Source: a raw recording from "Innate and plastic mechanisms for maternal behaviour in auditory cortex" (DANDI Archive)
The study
The authors image calcium in auditory cortex neurons of female mice while playing tones, recorded pup distress calls, and calls morphed to be faster or slower. They ask how much of the cortex's sensitivity to pup calls is innate and how experience with pups and oxytocin shape it.

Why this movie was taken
It is one of many unedited recordings in the collection, not chosen for what it shows. The mouse (C57BL/6) was a naive virgin, co-housed with a mother and litter and tested for retrieval every 12 h. During co-housing, slowed calls were played while halorhodopsin was used to inhibit her oxytocin neurons. Imaging was 24 h after her first pup retrieval. Tempo-morphed calls (changed interval between syllables) were played during the recording; sound times are not stored, and the session name's numbers are unexplained. A single grey panel shows in vivo two-photon imaging of synapsin-driven GCaMP6f in neurons (brighter when calcium rises with firing). The clip covers 0 to 59.14 s at about 3.9 frames/s, raw frames 489-722 of 820, with a 3-frame (0.8 s) running mean, light smoothing, fixed contrast and gamma 0.7. No motion or bleaching correction; orientation and scale unknown.

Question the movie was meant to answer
Which auditory cortex neurons, if any, change calcium signal while tempo-morphed calls are played in a mouse with this history?

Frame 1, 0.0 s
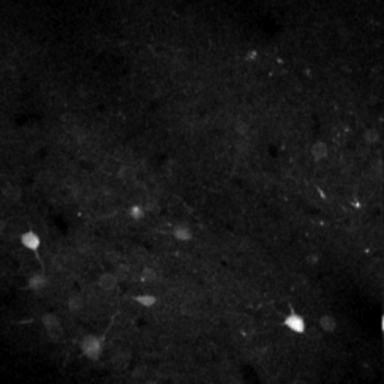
Neurons of the auditory cortex are being watched in a living mouse, in a plane holding scattered cell bodies, stretches of dendrite and a dim felt of neuropil. Each neuron sums excitation relayed from thalamus and cortex against local inhibition. When it fires, calcium enters through voltage-gated channels and GCaMP6f brightens within tens to hundreds of milliseconds, then fades over roughly a second or less, so brief bursts here will be blunted by the averaging. Synapsin drives the sensor in excitatory and inhibitory neurons alike, so cell type is not identified. The experiment asks which cells follow pup calls whose syllable interval has been changed, in a female that learned to retrieve while her oxytocin neurons were inhibited during slowed calls.

At this moment most visible neurons look quiet: their somata are faint discs barely above the neuropil, as expected at low resting calcium. A few somata are far brighter, two with a clear process attached. They may be firing, but their evenly filled bodies, without a dark nucleus, could equally reflect heavy sensor expression, or sensor in the nucleus, which often marks stressed cells. One frame cannot separate these; rise and decay over the coming seconds can. The small bright points are probably dendrite or axon segments crossing the plane, and the dark gaps probably vessels.

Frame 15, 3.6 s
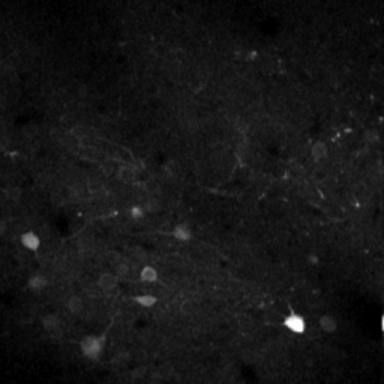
One neuron has just fired, probably a short burst of spikes. The soma above the spindle-shaped cell was a faint disc until about 3.1 s, then brightened within roughly half a second to a clear ring, with a thin process beside it. The dark centre is the nucleus, from which GCaMP6f is largely excluded, so this looks like a healthy cell whose cytoplasm filled with calcium. Its neighbours barely changed, so the response is sparse, as is common in auditory cortex. Without sound times, it could be call-evoked or spontaneous.

Fine neurites also appear, some near 2.3 s and more by 3.6 s. They may carry calcium from back-propagating spikes or local dendritic or axonal activity, but slight axial motion could bring them into the plane.

The brightest soma gains about a third in the first 1.5 s as a long process and a thinner one on its far side light up near 1 s, then keeps most of that signal. It was therefore probably firing as the clip began, on top of any heavy expression. The bright soma at the far side loses over a third of its signal between 1.5 and 3.6 s and its process fades, most simply as calcium is cleared after earlier firing.

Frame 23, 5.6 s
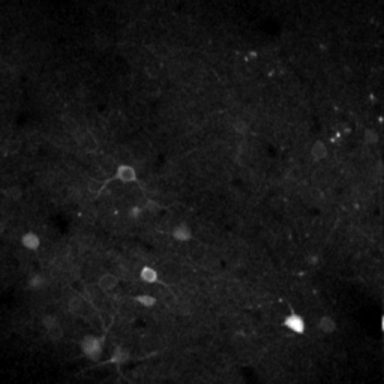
At least two more neurons have fired, and the ring-shaped cell from the last note is firing again. A soma in the upper left of the group, previously a faint ring, brightens between 4.9 and 5.4 s, and its branching dendrites fill with signal while its nucleus stays darker. Calcium probably enters there as spikes back-propagate from the soma. Near the large dim soma, another cell and its long processes emerge at about the same time. The ring-shaped cell never returned to baseline and climbs further by 5.6 s, its process now clearer, so the "short burst" in my last note is better read as sustained or repeated firing.

Near-simultaneous onset in separated cells suggests shared input, perhaps a call or a spontaneous network event; sound times would be needed to tell. The spindle cell and most others stay flat, so a focus shift alone is unlikely to explain it. The fine neurites seen at 3.6 s had mostly faded by 4.6 s, but slight motion may contribute, since the brightest cell's process also fades and returns.

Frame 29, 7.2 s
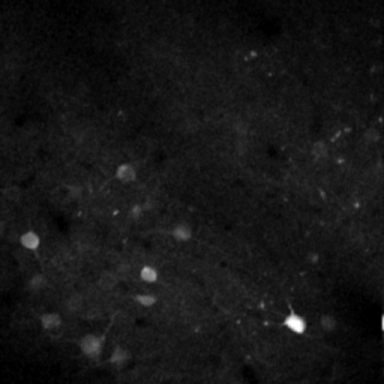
The group that lit up together is now recovering, as calcium is pumped and exchanged out after firing slows or stops. The branching neuron and the ring-shaped cell peak near 5.9–6.1 s, then dim over about a second. Their dendrites, and the long processes of the lower cell, fade faster than the somata. Thin processes have more membrane per volume, so they probably clear calcium sooner.

The ring-shaped cell also loses its dark centre by about 6.7 s, its nuclear signal peaking slightly after the cytoplasm. Nuclear signal probably lags. A small focus shift toward the edge of the cell would look similar, but neighbouring somata hold steady to within about a tenth.

As these fade, two more cells rise. The evenly filled soma at the group's outer edge nearly doubles between 6.7 and 7.2 s with its process, and an angular, previously faint soma between it and the large dim cell triples by 7.2 s. Since the cells around them barely change, firing is likelier than a shift. Activity may be passing to these cells, or shared input may reach them late.

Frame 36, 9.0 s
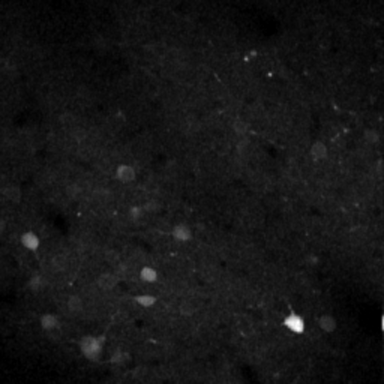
The angular cell near the edge of the group finishes a burst, while the other recently active neurons keep settling. Its soma peaks near 7.7 s at about five times its earlier signal, then loses half of that by about 9 s. The cell below the outer neuron, which lies close to it, does not follow, so calcium entry and clearance explain this better than a change of plane. The outer evenly filled soma peaks by about 7.5 s and falls gently. The branching neuron dims until about 8.2 s, losing its visible dendrites, as expected when calcium is extruded after firing slows. The cell above the spindle neuron loses about a third but is still well above its faint state before 3.1 s. That is long for GCaMP6f after one burst, so firing probably continues at a lower rate.

Around 8.2 s several neurites appear in separate places, while fine processes beside the brightest cell fade. This exchange fits tissue motion better than coordinated firing. A short neurite with a bright tip, visible at 8.2–8.7 s, could be a local calcium event or the same shift.

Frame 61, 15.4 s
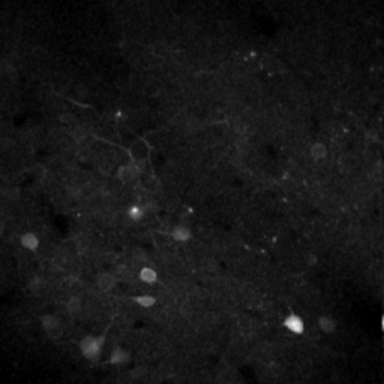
Several neurons fire in two separate episodes after a quiet stretch. Near 12.3 s the cell beside the large dim soma brightens together with its radiating dendrites, probably the same cell that was active near 5 s. Its dendrites have mostly faded by 13.3 s while the soma stays raised, again fitting faster clearance from thin processes.

The cell above the spindle neuron declines slowly until about 14.6 s, then fires again, showing a bright cytoplasmic ring by 15.4 s while the spindle neuron barely changes. The ring's return with renewed calcium favours nuclear lag over focus shift for its earlier loss.

About half a second earlier, a compact structure farther up the group brightens sharply, probably a soma cut near its edge. Branching dendrites above it peak near 14.8 s and are already fading by 15.4 s. They repeat the pattern seen near 2.3 s, so they probably belong to one neuron. The faint ring soma behind them stays dim, and its own dendrites at 5.6 s ran elsewhere, so they are not its branches. Beads scattered across mid-field also begin to brighten together, as boutons along one active axon would. These staggered onsets could still share input, call-driven or spontaneous.

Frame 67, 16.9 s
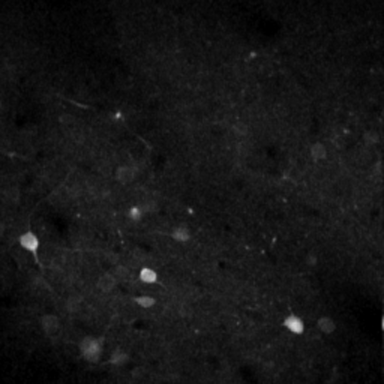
The outer neuron, whose evenly filled soma rose near 7 s, now fires strongly about a second after the cell above the spindle neuron. It is flat until about 16.1 s, then climbs steeply to 16.9 s as thin processes light up from both ends of the soma. Calcium entry during spiking probably explains this, because a focus shift would not selectively brighten one soma so much. Even filling here therefore does not mean an unresponsive cell.

The cell above the spindle neuron peaks near 16.1–16.4 s with its process filled, then both begin to fade. Its dark centre fills in as the cytoplasm dims while its outline stays sharp, supporting a slower nuclear signal. The compact structure dims too.

The beads across mid-field reach several times their resting signal by about 16 s, then fade in step. Their shared course fits spikes travelling along a single beaded axon, calcium entering each bouton; nearby somata hold steady, so a shift in depth explains it less well.

The outer cell also followed the ring-shaped cell near 7 s, so my suggestion of activity passing between cells regains some support. Two repeats could be chance, or different delays to shared input.

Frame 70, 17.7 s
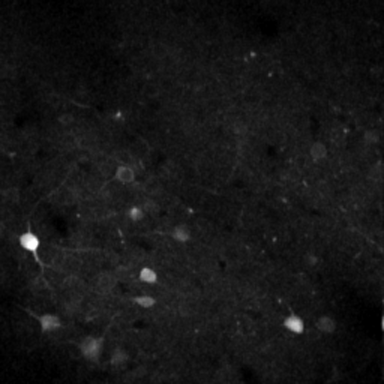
The outer neuron keeps firing, and two of its neighbours probably join it. Its soma climbs steeply to 17.4 s and is still near its peak at 17.7 s, too bright on this display to judge a plateau. The process leaving the soma now shows a fork, so calcium is raised in proximal branches as well as the soma, consistent with back-propagating spikes.

From about 17.2 s the ring-shaped soma farther up the group gains a clearer cytoplasmic rim around a dark nucleus, and then a thin process; this is a small response beside its burst near 6 s. Between 17.2 and 17.7 s the angular soma that fired near 7.5 s brightens severalfold and a tapering process appears. Its size and the steadiness of the spindle cell and of other somata make firing likelier than a focus shift.

The cell above the spindle neuron keeps fading. Onsets staggered over about two seconds could reflect different delays to shared input or recurrent spread.

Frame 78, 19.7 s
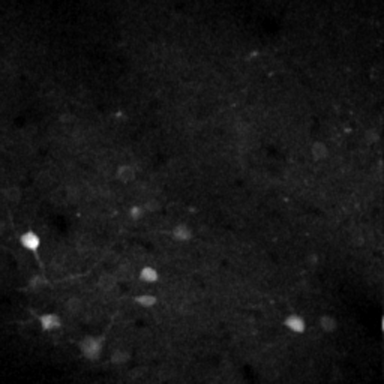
The angular cell completes its burst and the cell above the spindle neuron fires again, while the outer neuron keeps its calcium high. The angular soma reaches about seven times its earlier signal by 18.4 s with processes on one side, and still holds most of it at 19.7 s. The nearby somata stay steady, so this is calcium entry rather than a change of plane. The cell above the spindle neuron stops fading and regains nearly a third between 17.9 and 18.9 s, probably from a few more spikes.

The upper ring cell's rim and thin process largely fade by 18.4 s, consistent with a brief burst followed by calcium extrusion. The outer soma loses only about a tenth by 19.5 s, although its branches have been fading since 17.9 s. Continued firing could hold it up, but abundant GCaMP6f would also buffer calcium and slow its decay, and partial saturation may hide some of the fall.

From 18.9 s a faint soma just below the outer cell begins to brighten, and a long process emerges beside it. The process passes close to the outer cell's fading branch, so its owner is uncertain, but steady neighbours make calcium entry likelier than a shift in depth.

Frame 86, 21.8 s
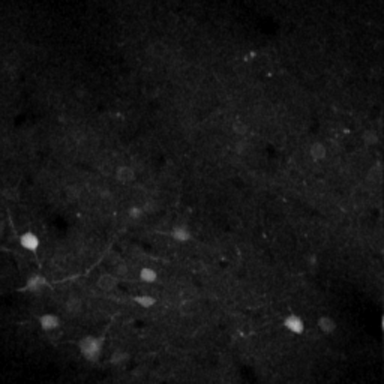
The outer neuron is now clearly recovering: its soma dims gradually from 19.7 to 21.8 s and its descending process thins out. This takes longer than GCaMP6f usually needs after one brief burst, so tapering spikes or calcium buffering by abundant sensor probably prolong it. The angular soma beside the large dim cell also dims by about a third and loses its visible processes, as calcium is cleared.

The soma below the outer cell is now the one gaining calcium. It climbs steadily to about four times its 18.7 s signal by 21.2 s, and its long dendrite-like process can be followed farther by 20.7 s, then fades slightly after 21.0 s. The process now appears to join this soma, with another on its opposite side, so it probably belongs to this cell. Its gain takes over two seconds, whereas a back-propagating spike takes milliseconds, so repeated spikes that build up calcium would fit. Soma and process peak together while the spindle cell and distant somata hold steady, so firing is likelier than tissue shift, though a small shift could add to it.

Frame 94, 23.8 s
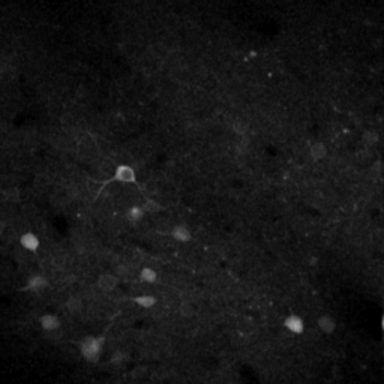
The upper ring-shaped neuron fires strongly, probably a burst of spikes, while most of its neighbours do not. Its soma is still faint at 23.0 s, then by 23.6 s a bright cytoplasmic rim surrounds a darker nucleus, and it brightens further by 23.8 s. Several thin processes fill from the soma at the same time, at least two curving away on one side and a fainter one on the other. This fits calcium entry as spikes back-propagate into proximal dendrites, and the branches follow the same courses as in its burst near 6 s.

The compact soma just below roughly doubles over the same interval, perhaps through shared input, although slight plane movement could contribute.

The outer neuron keeps dimming slowly. The long process of the cell below it is mostly lost by 22.8 s while its soma persists, consistent with focus shift or faster dendritic clearance.

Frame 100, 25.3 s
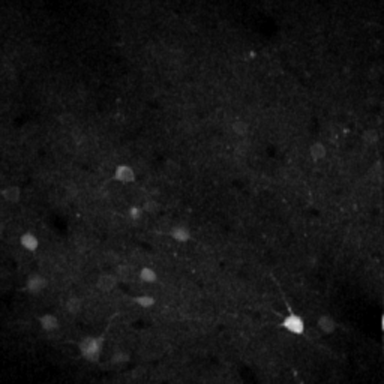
The bright, evenly filled neuron set apart from the main group now fires strongly, about a second after the upper ring cell. Its soma starts climbing around 24.3–24.6 s and keeps brightening to 25.3 s. A long process becomes visible from 24.6 s and shorter ones clearer by 25.3 s, so calcium probably enters proximal dendrites as spikes invade them. The rise over most of a second suggests repeated spikes, though averaging also slows it. Faint somata elsewhere look slightly clearer, hinting at a small depth shift, but the dim cell right beside it hardly changes, so focus alone is unlikely.

The upper ring cell recovers meanwhile: its thin processes largely fade by 24.8 s, before its soma, and its rim dims toward the level of its nucleus. This repeats the faster dendritic clearance seen earlier. The compact soma below it dims as well.

The outer neuron does not fire this time, so activity is not following one fixed path between cells. A delayed shared input or independent firing would both fit.

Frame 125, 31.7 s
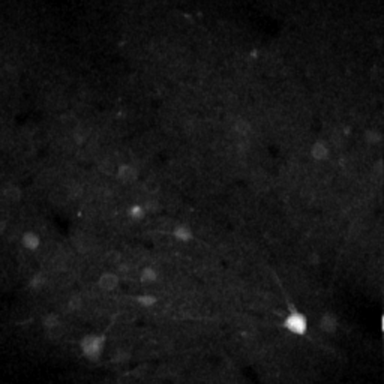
A neuron that had been almost silent now fires. The faint ring beside the cell above the spindle neuron shows a bright cytoplasmic rim, a dark nucleus and a stout dendrite-like process at 29.7 s. The process has largely faded by 30.7 s, while the rim stays slightly raised at 31.7 s. This fits a brief burst with calcium entering soma and proximal dendrite. About a second and a half earlier, the compact soma below the upper ring cell brightens sharply, then partly recovers; the ring cell above it only keeps fading, so these two need not fire together.

The brightest neuron dims by almost a third between 26.6 and 29.7 s, then climbs again from about 30 s and by 31.7 s exceeds its 26 s level. Its long process is mostly lost over the same decline and returns by 30.7 s, while the dim cell beside it holds steady. Calcium clearance followed by renewed firing explains both better than a shift in depth. Punctate neurites beside it do the reverse, perhaps with activity of their own or some small movement. The outer and angular cells continue their slow return toward resting calcium.

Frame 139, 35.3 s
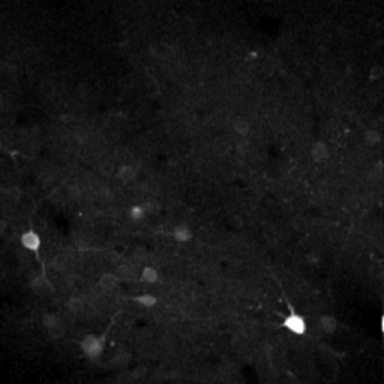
The outer neuron fires again, probably a burst. Its soma is steady until about 34.1 s, barely higher at 34.8 s, then bright by 35.3 s as processes fill from both ends, consistent with spikes carrying calcium into proximal branches. Its rim is now brighter than its centre, so calcium appears to rise first in the cytoplasm. The nucleus is therefore distinguishable after all, and its earlier even filling may partly reflect slower nuclear signal.

The cell above the spindle neuron brightens modestly over the same half second, with no clear one-second lead this time. That favours shared input, or chance overlap, over activity passing from one to the other. The spindle cell changes little.

Earlier, the compact soma fires once more, gaining about half again between 32 and 32.8 s before fading. The brightest neuron keeps climbing until about 33 s with several processes lit, then stays high; part of its soma is at the display limit, so its later course is only partly visible. Small bright spots beside two other somata from about 33.0 s, mostly fading by 34.8 s, could be local calcium events or neurites shifting through the plane.

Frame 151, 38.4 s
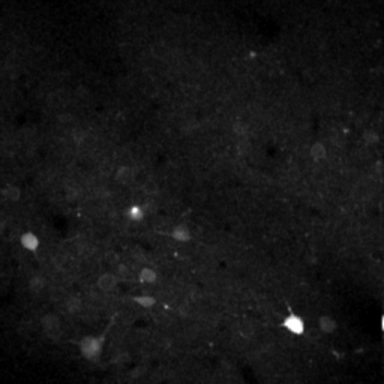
The outer neuron's burst ends and it starts clearing calcium, while the compact soma below the upper ring cell fires later, on its own. The outer cell peaks near 35.8 s, when its upper process can be followed along a long curve, so calcium rose well out into that branch. The upper process has mostly faded by 36.4 s and the lower one by 37.4 s, whereas the soma dims slowly. Its bright rim evens out with its centre, which again fits nuclear signal lagging the cytoplasm.

The compact soma dims until about 37.4 s, then brightens steeply by 37.9 s and further by 38.4 s. The upper ring cell stays faint, supporting independent firing of these two neighbours. The brightness is concentrated at one side, so the plane probably grazes this cell.

Small spots beside the spindle cell and the cell above it appear from 35.8 s, dim together at 36.9 s and return. Their shared flicker favours neurites moving through the plane over local calcium events. The brightest neuron's processes also thin after 36.4 s, but its saturated soma hides whether firing fell.

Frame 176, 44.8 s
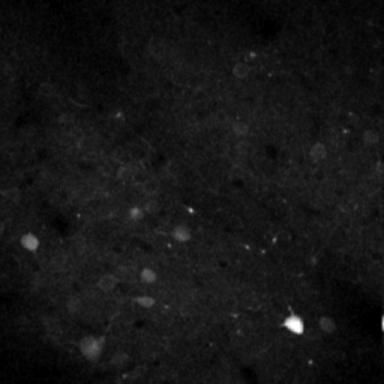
The cell above the spindle neuron fires again, probably a short train of spikes, about a second and a half after the compact soma. It was an evenly dim disc at 38.4 s; by 39.4 s its rim is bright. It stays raised at 40.5 s, then fades toward its earlier level. The spindle neuron barely changes, so focus alone does not explain the rise. Near 15 s the same two cells were only about half a second apart, so no fixed delay links them. The compact soma takes roughly five seconds to fade; tapering spikes or strong calcium buffering could prolong it.

A second group fires near 42.5 s. The outer neuron rises by more than half, and two ring-shaped somata away from the main group, almost invisible before, brighten severalfold around dark nuclei within about a second. Three separated cells rising together suggest shared input, call-driven or spontaneous.

From 43.5 s the mid-field beads that lit together near 16 s brighten in unison again, reaching several times rest by 44.5 s. The same set repeating with one time course fits spikes in a beaded axon better than a depth shift, while somata nearby hold steady. Fainter fibres that come and go elsewhere may still reflect movement.

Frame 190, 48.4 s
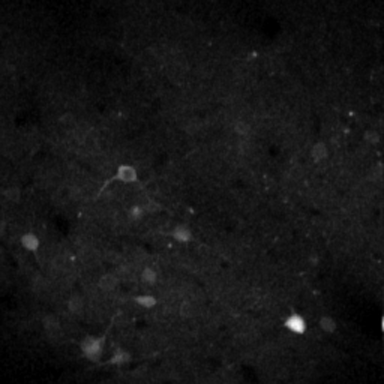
Two neurons fire about three seconds apart, first the star-shaped cell beside the large dim soma, then the upper ring cell. The star-shaped soma emerges by 45.3 s and is brightest near 46.1 s, when long processes radiate from it. Most of these fade by 46.6–47.1 s while the soma stays raised, as in its 12.3 s episode. That repeat supports a burst with calcium entering the dendrites and clearing faster there than in the soma. One of the two distant ring-shaped somata that rose at 42.5 s brightens again with it, peaking near 45.6 s.

The upper ring cell is still a faint outline at 47.9 s. By 48.4 s it has a bright rim around a darker nucleus, a clear process on one side and a thinner one on the other, probably from spikes invading its proximal dendrites. The compact soma below it has hardly begun to change.

The beaded points in mid-field fade gradually and together from about 45 s, as calcium would clear from boutons after an axon stops firing. The outer neuron's lower process reappears although its soma stays steady, which fits a small depth shift.

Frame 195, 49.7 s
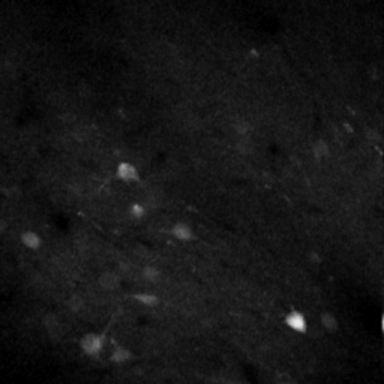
The upper ring cell reaches the peak of its burst and starts to clear calcium, just as the tissue moves. Its cytoplasmic rim is brightest around 48.6–49.2 s, when processes can be followed farthest on both sides and faint branches appear above it, consistent with spikes carrying calcium into several dendrites. Those upper branches may be its own, though their connection to the soma is not clear. The processes fade from 49.2 s while the soma stays bright, repeating the faster dendritic clearance.

The dark nucleus is mostly lost by 49.7 s. Slow nuclear signal could explain this, but from 49.2 s points across the field smear into short streaks, somata shift together and the usually steady spindle cell thins and dims. Movement, probably including depth, therefore contributes to both the filling and the loss of processes.

The compact soma below more than doubles between 48.1 and 49.2 s, as it did more weakly during the ring cell's 23.8 s burst. Its rise starts before the movement, so shared input to the two cells is plausible, although the shift blurs its later course.

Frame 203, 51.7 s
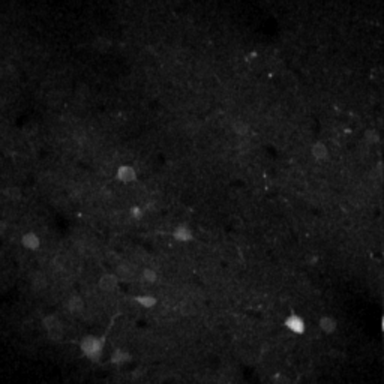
The upper ring cell keeps recovering from its burst, probably because firing has slowed and calcium is being removed, while the tissue moves in depth and then largely returns. The brightest neuron shows the excursion: its soma becomes rounder and loses its short process at 50.4–50.7 s, then regains both its angular outline and the process by 51.5 s. Faint fibres near it appear and fade in the same window, so they more likely crossed the plane than carried calcium signals.

By 51.7 s the spindle cell and several faint somata have sharper outlines again, yet the upper ring cell remains dimmer and without visible processes. Its decline is therefore probably real clearance. Its interior also stays close to its rim in brightness, which favours slow nuclear signal over movement as the main cause of the filling seen at 49.7 s.

The compact soma dims too, but its grazed cut makes that less certain. No new somatic burst stands out.

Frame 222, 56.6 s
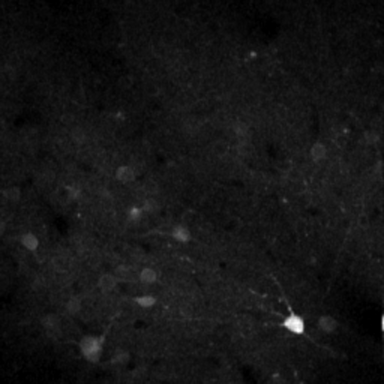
The brightest neuron, set apart from the main group, fires again, with calcium rising in its soma and several proximal dendrites. Its soma is lowest near 53.8 s, gains almost half by 54.8 s, pauses, then climbs again from about 55.8 s to nearly twice its low by 56.6 s. Its short process lengthens from 54.3 s and fragments appear beside the soma at 55.0–55.8 s. By 56.6 s a long beaded branch, shorter ones toward the group and a thin one on the opposite side radiate from it. Spikes invading the dendrites would explain the joint rise, in two steps of firing, and the dim cell beside it barely changes, so a depth shift is not needed.

The upper ring cell returns to a faint rim around a darker centre by about 54.3 s and keeps fading, its nucleus distinguishable again. A small branched structure beside it appears within about half a second near 55.3 s and mostly fades by 56.6 s, probably a brief calcium signal in a cell grazing the plane, although neurites crossing it would look similar. The cell above the spindle neuron gains a slightly brighter rim at 56.6 s, perhaps the start of a burst.

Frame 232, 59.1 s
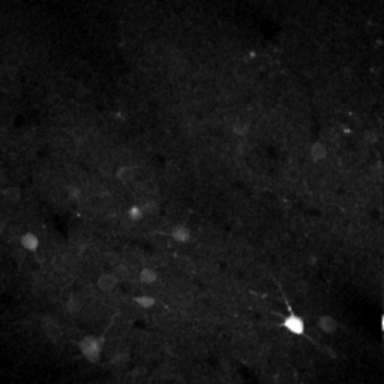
Three neurons of the group fire almost together: the cell above the spindle neuron, the compact soma and the outer neuron. All three are clearly brighter by 57.1 s, probably from short spike bursts. The spindle cell and upper ring cell barely change, so depth shift alone cannot explain it. The rim that had begun to brighten at 56.6 s in the cell above the spindle neuron was the start of this rise, spread by the averaging. The brightest neuron had already been rising for over two seconds, though its steepest climb overlaps theirs, and the outer neuron does not lag the cell above the spindle neuron by a second as it did near 16 s. Shared input, call-driven or spontaneous, fits better than a fixed relay.

The cell above the spindle neuron recovers first: its bright rim evens out with its nucleus by 57.9 s and dims by 58.4 s. The outer neuron's descending process thins from 57.9 s while its soma fades more slowly, again suggesting faster dendritic clearance. The compact soma also declines gradually. Nearby beads brighten and fade with the group, from either calcium or movement. The brightest neuron stays high with part of its soma saturated, blurring its course.

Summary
Auditory cortex neurons weigh excitation from thalamus and other cortical cells against local inhibition. When they spike, calcium enters and brightens GCaMP6f; pumps and exchangers then remove it. Here firing was intermittent and confined to a minority of cells at any moment. The cell above the spindle neuron fired at about 3–6, 15–16, 19, 39 and 57 s. The upper ring cell fired strongly near 6, 24 and 48 s; the outer neuron near 17, 35 and 57 s and more weakly near 7 and 42 s; the star-shaped cell near 5, 12 and 46 s; the angular cell near 7.5 and 18 s; and the compact soma at 15, 28, 33, 38 and 57 s. The cell below the outer neuron built up calcium slowly to 21 s, the faint ring fired at 29.7 s, and two distant rings rose at 42.5 s. The brightest neuron lost about two thirds of its signal between 8 and 23 s and rose again from 24, 30 and 54 s, so much of its brightness was calcium. A row of beads, probably one axon, lit in unison near 16 and 44 s. The spindle neuron showed no clear burst. Tissue motion, clearest at 49–51 s, explains some neurites that came and went.

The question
The movie answers this only partly. It shows which neurons changed calcium during the session: at least ten, most clearly the upper ring cell, the cell above the spindle neuron, the outer neuron, the compact soma, the star-shaped and angular cells and the brightest neuron. It cannot show that calls caused any of this. Sound times are not stored, and spontaneous firing would look the same. Another recording of the same field, with prototypical calls, also shows intermittent firing in the outer, compact and brightest cells, so such activity is not particular to tempo-morphed calls. The movie therefore says nothing about preference for call tempo, and one animal without a control cannot reveal effects of oxytocin inhibition.

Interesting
1. Dendrites lost signal before their somata, repeatedly in the cell above the spindle neuron and the outer, star-shaped and angular cells. In most bursts proximal processes fell to half in about 0.5–2 s, against 1–4 s in the soma. Higher membrane-to-volume ratio could speed extrusion, as it contributes to faster calcium decay in spines than in dendrites (PMC2034355). I am fairly confident of the difference, less of its cause, since depth shift also removes processes. Faster volumetric imaging with a calcium-insensitive second label would help.

2. Bright cytoplasmic rims evened out with the nucleus over about a second (6–7, 16, 24–26, 35–37, 49–52 s), mostly without movement. In cultured hippocampal neurons the nuclear envelope causes no measurable delay (PMC1950097), so slower nuclear signals (PMC10060165) may reflect diffusion and buffering rather than a barrier. Nuclear calcium can drive transcription. Separate nuclear and cytoplasmic sensors would test this.

3. Partnerships between cells changed: the compact soma led the cell above the spindle neuron by about 0.5 s at 15 s and 1.5 s at 38 s, rose with it at 57 s, and fired without it at 28 and 33 s. Shared input whose effect varies with network state is possible, but with so few events chance is too. Longer motion-corrected recordings, with silent and sound-timed periods and shuffled controls, would test it.

